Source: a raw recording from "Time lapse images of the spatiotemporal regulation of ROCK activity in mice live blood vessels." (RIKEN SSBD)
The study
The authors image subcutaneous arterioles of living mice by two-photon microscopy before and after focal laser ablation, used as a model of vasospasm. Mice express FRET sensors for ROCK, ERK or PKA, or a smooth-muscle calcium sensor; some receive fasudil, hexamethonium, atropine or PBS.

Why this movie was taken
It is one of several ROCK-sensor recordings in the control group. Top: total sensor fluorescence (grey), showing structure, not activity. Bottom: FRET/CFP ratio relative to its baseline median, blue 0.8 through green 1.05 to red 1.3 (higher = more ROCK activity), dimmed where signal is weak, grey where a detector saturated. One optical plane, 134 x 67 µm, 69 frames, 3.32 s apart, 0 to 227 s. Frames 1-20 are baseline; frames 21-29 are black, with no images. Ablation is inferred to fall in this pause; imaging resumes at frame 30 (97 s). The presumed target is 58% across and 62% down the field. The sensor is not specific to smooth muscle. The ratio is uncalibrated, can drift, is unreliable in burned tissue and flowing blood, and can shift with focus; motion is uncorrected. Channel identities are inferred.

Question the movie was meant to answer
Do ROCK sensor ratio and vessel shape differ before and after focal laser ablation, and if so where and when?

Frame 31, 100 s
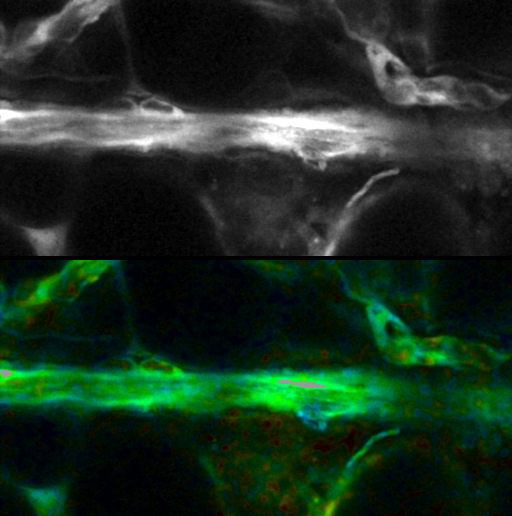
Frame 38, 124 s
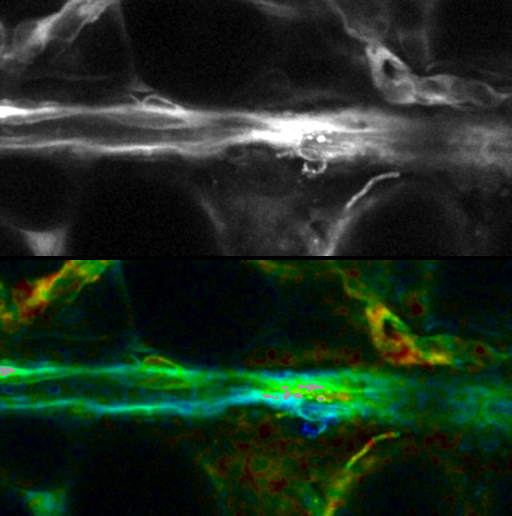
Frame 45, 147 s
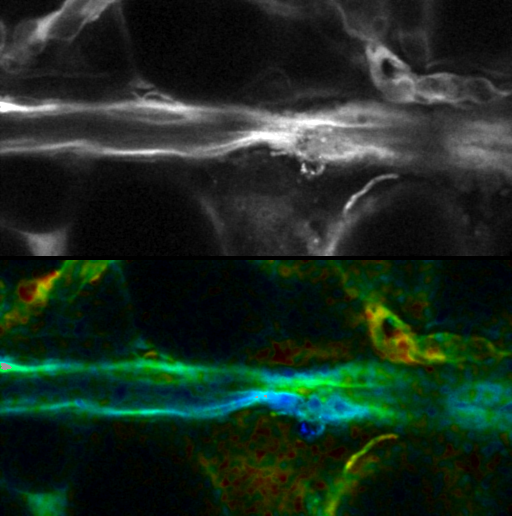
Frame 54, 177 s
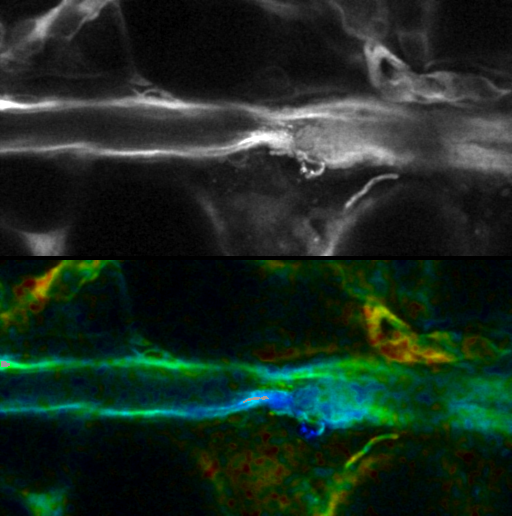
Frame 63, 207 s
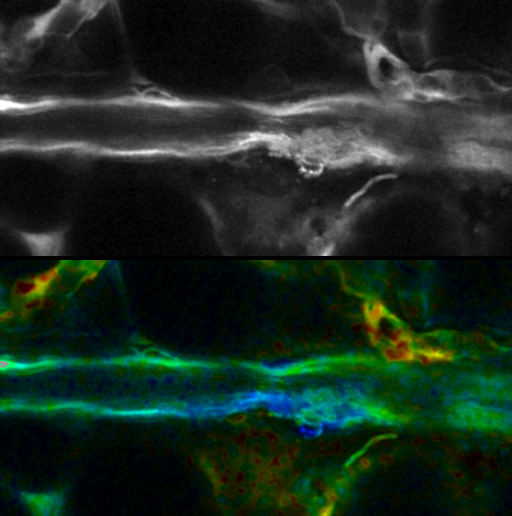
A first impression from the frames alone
A ROCK-sensor rise spreads outward through perivascular tissue after the arteriole has already constricted. The strongest ratio rise lies outside the arteriole. By the notes' measurements, tissue near the burn begins rising at 100-110 s, the structure 30-40 µm away jumps about 10% at 110 s, and the one about 75 µm away follows at 117 s. Their shapes change little, and baseline noise there was about 1%. The rise comes after the constriction seen at 97 s, so it is unlikely to have started it. In other laser injuries, damaged cells release ATP and set off calcium waves in neighbours, and calcium can activate ROCK in fibroblasts. A relayed signal of this kind into pericytes, endothelium or fibroblasts is my inference.

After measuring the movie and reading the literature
Tissue around a burned arteriole responds late
After a laser burn has clamped a tiny artery shut, a sensor of the enzyme ROCK steps up in some tissue outside the artery, and in two of the four movies where timing could be tested, this one included, places near the burn tended to respond before places farther away.

Limits first. The cause is untested: no raw channels, dead sensor, fasudil comparison or blocker could be used, and the source paper could not be found. Timing order failed in two of the four movies where it could be tested.

When imaging resumes the arteriole is already clamped, 10.5 um wide against 17.6 um before; it narrows to 8.9 um and reopens from about 120 s. For three frames the bright structures outside the wall keep their ratio. Then the one beside the upper wall, 32 um from the burn, steps from +0.6% to +19% in four frames, against noise of 0.45%. One 79 um away follows two frames later; a strand 18 um away begins slightly sooner. The two larger structures stay raised for two minutes. The left wall, a lower-left triangle and some other cells outside the wall do not step.

Focus does not explain this movie: brightness shifts before the ratio does, and the two are uncorrelated across tiles. Rebuilt channels move apart as FRET should, but under an assumed weighting.

Are near places first? Here, yes as a trend: a simultaneous rise with the measured noise cannot give the observed slope, and almost no other origin orders the onsets as well as the burn. But distance is confounded with about three structures, there is no gradient inside them, and tiles left of the burn show none.

Across five other movies, tissue outside the wall rises clearly in control 191212_4a and PBS 200617, probably in 200115_3b where focus also changes, hardly in the hexamethonium movie, and 191229 is untestable. PBS shows falling amplitude with distance and an overall order (18 block medians, rho 0.66), yet only below the vessel (rho 0.76), not above (0.08), with the burn placed by eye. 191212_4a and 200115_3b show no order. In PBS the nearest tissue is already up 5-8% at the first frame, so 'after constriction' cannot be generalised; here constriction itself was unseen.

My reading, about 55%, is an injury signal reaching some extravascular cells. Unequal cell delays, mechanical pull or changed flow remain. The nearest opened work is PMC13738708: laser injury sends ATP-dependent calcium waves through endothelium. PMC11548655 shows calcium raising ROCK activity in cultured fibroblasts and notes cross-reaction of an earlier two-colour sensor. What is left as new is a delayed ROCK-sensor step outside the wall. Next: raw-channel onset against distance at faster sampling in every control and fasudil file.

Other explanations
1) Focus or plane shift: against, A's brightness drops about 10% at frame 30 while its ratio stays flat for three frames, then the ratio jumps with brightness steady; tile ratio and brightness changes are uncorrelated here (rho 0.02). For focus: up to 2.8 px motion at frame 31, and in 200115_3b the two do correlate (rho 0.43), so that movie is not clean; PBS has weak correlation (-0.19) and scan-line glitches. About 8%. 2) Drift, bleaching, detector: against, unstepped regions and different step frames. About 2%. 3) Autofluorescence or leak: total signal does not rise; not excluded without raw channels. About 5%. 4) All cells triggered at once with cell-type-specific delays: simultaneous onset is excluded in 2 movies, but type-specific delay is not, since here distance and structure are confounded and PBS is one-sided. About 30%. 5) Mechanical pull, changed flow, ischaemia or reperfusion: untested; A and the strand rise while the vessel is still clamped, the upper-left rise ends as it begins to reopen. About 20%. 6) Cross-talk of the sensor with another kinase: untested; compatible with an outward signal. About 35%. Items 4-6 overlap, so these do not sum to one.

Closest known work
PMC13738708 (opened; only abstract-length text available): laser injury of endothelium sends a Ca2+ wavefront about 200 um, needing extracellular ATP and IP3-dependent release; in vivo, vasoconstriction and bidirectional Ca2+ waves. Same: focal laser injury, constriction, outward signal. Differs: calcium in endothelium. Left as new: a delayed ROCK-sensor step in tissue outside the arteriole wall. PMC11548655 (opened, passages): ionomycin raises RhoA and ROCK sensors in cultured fibroblasts via CaM/CaMKII; also says an earlier two-colour ROCK sensor cross-reacted with other kinases. PMC7383902 (opened, passages): review of intravital biosensors; RhoA/ROCK in pancreatic cancer only in the passages found. Not opened, abstracts only: PMC4337632, ERK activity spreading from cell to cell and from wounds in live mouse skin; PMC5112504, ATP-driven ERK in stretched bladder.

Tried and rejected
Simultaneous rise plus noise, and amplitude bias of the half-rise measure, as explanations of the order in this movie and PBS: rejected (partial rho 0.69 and 0.34). A smooth sweep within each structure: not found. A propagation speed: dropped, slopes differ by side (PBS 0.026 above, 0.234 below). A single diffusion front with no response delay: the 32 and 79 um times imply a start near 107 s, well after the burn (inference). Per-region sigmoid fits in the 5 s movies were often unstable, with 7 PBS regions giving rho 0.25, p 0.59, which also speaks against a strong order. A nerve role from the hexamethonium movie: not claimed, n = 1. Could the display have produced it? It is one uncorrected plane, smoothed, with hue clipped at 1.3 (up to 9% of pixels in one region) and weak signal dimmed; clipping can only flatten a rise, and smoothing acts within a frame, so neither makes a delayed step. Nothing was averaged over time, but the burn and constriction fall in the unrecorded pause. Channels cannot be checked raw. Not opened: PBS 200604, hexamethonium 10c.

